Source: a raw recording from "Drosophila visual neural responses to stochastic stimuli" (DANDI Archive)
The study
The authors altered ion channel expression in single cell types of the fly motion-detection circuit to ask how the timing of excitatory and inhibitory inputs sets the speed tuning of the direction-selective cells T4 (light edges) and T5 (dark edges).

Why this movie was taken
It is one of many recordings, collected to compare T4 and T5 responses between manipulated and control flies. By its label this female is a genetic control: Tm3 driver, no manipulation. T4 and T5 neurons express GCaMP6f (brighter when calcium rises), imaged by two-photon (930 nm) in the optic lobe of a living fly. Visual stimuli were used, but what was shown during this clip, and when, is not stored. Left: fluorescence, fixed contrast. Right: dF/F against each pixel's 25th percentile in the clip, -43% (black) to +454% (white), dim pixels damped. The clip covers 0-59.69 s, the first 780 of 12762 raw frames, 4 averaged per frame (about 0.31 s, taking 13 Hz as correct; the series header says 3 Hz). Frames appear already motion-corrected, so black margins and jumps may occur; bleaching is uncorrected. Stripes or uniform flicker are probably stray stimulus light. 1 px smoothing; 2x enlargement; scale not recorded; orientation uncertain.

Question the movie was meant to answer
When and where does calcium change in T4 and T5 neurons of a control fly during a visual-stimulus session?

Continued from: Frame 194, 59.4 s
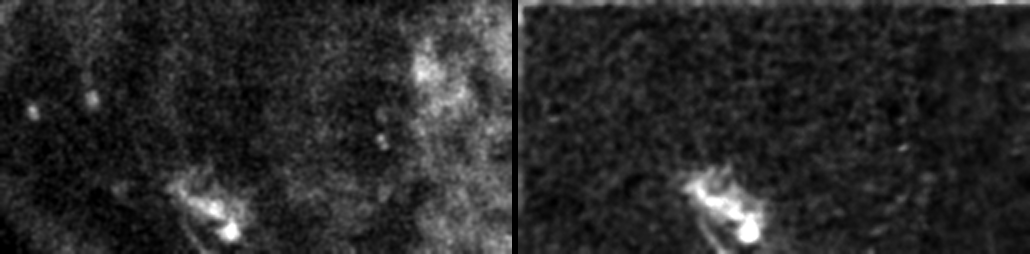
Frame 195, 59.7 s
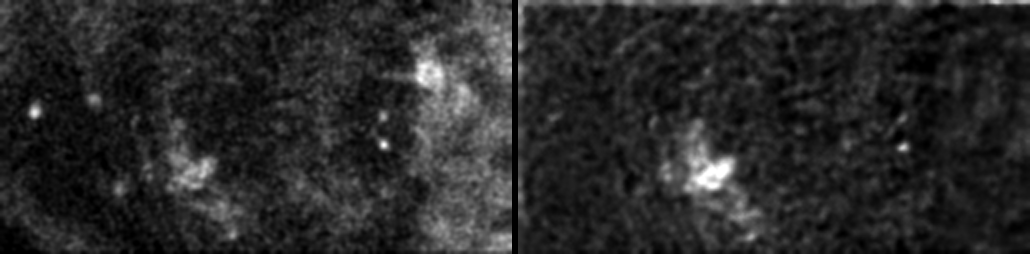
The calcium wave takes its next step along the outer band of T4 or T5 terminals, just as it did at 11.7 s. The near-saturated body at the rim end has faded to a weak trail, and a bright, irregular mass with branches now lies further along, toward the fibres. Its place and outline match the patch at 11.7 s, so the same columns are probably answering the same light edge in the same order. The trailing end has lost most of its signal within 0.3 s, as it did in the first wave.

The pair beside the cell bodies sharpens and brightens, and all the spots step the same way by about a third of their width; that part is displacement. The active mass has moved several times further.

Over this minute T4 and T5 therefore responded in five brief waves about 10-13 s apart, near 11-13, 23-25, 33-36, 46-48 and from 59 s. The first, second and fifth ran from the rim end toward the fibres, the third and fourth ran back. Between them, the terminals rested whether the display was probably dark or bright. The clip ends before this last wave finishes.

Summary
T4 and T5 compute motion from differently timed excitatory and inhibitory inputs. Preferred-direction motion depolarises them and raises calcium; opposite motion is suppressed (known from other work). In this control female, calcium swept along curved bands of terminals, probably lobula plate layers, in five brief waves: about 11-13, 23-25, 33-36, 46-48 and from 59 s. Each column was active for one or two frames before its neighbour. The first, second and fifth waves ran from the curved rim toward the oblique fibres; the third and fourth ran back. The fifth repeated the first in place, shape and order, 48 s later, until the clip ended. Between waves the terminals rested.

The even background glow, probably stray screen light, rose during the first, third and fifth waves and fell during the second and fourth. Waves one, three and five were therefore probably light-edge responses of T4, and two and four dark-edge responses of T5. The lobe also moved slightly (for example at 0.3-3.4, 19.1, 32.0, 48.3 and 54.5 s), but those larger shifts lit no band, and activity did not track displacement. The GCaMP6f-rich region beside the bands is probably the cell-body cortex; its round patches brightened and faded more slowly than the terminals.

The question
Largely answered. Calcium changed in restricted columns that moved along the bands, strongest in the band farther from the cell bodies and in a neighbouring band. No layer rose as a whole at once, as expected when an edge covers only a few columns at a time. Three other flies of the dataset, two Tm3-driver controls and one RNAi-transgene control, responded at the same session times, and the glow changed in step, which ties the waves to a shared stimulus even though its record is missing. In this plane the probable dark-edge waves were much weaker: about a sixth of the first wave's summed signal for one direction and less than a tenth for the other. That ratio differs between flies; in one control the dark-edge waves were the stronger, so it may reflect depth and position. T4 and T5 can be separated only through the inferred edge polarity. Direction tuning is suggested, not measured, and speed tuning cannot be read from one apparent speed. The clip says nothing about manipulated flies. Times assume 13 Hz.

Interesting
1. Waves in opposite directions used neighbouring bands: the probable light-edge wave that ran back lay closer to the cell bodies than the first. Layers 1 and 2 prefer opposite horizontal directions, and layer 1 borders the chiasm while layer 4 borders the cell bodies [PMC5582866, PMC4496578]. The outer bands may therefore be layers 1 and 2, with moderate confidence, since orientation is uncertain. Stimulus directions and a neuropil marker would test it.

2. The rim and oblique fibres brightened with the probable light edges, starting before the main band at about 9 and 57 s, and not with the dark ones; a thin line between distant spots brightened at 23.4 s, with a dark edge. They may be T4 and T5 dendrites or axons outside the lobula plate. This is a guess; imaging T4 or T5 alone would settle it.

3. Steady bright and dark periods of several seconds evoked no wave, although the glow stayed at twice its low level. Motion or change, not brightness, drives these cells here, as in other work. Logged screen signals and repeated edges at several speeds would turn these waves into tuning curves.

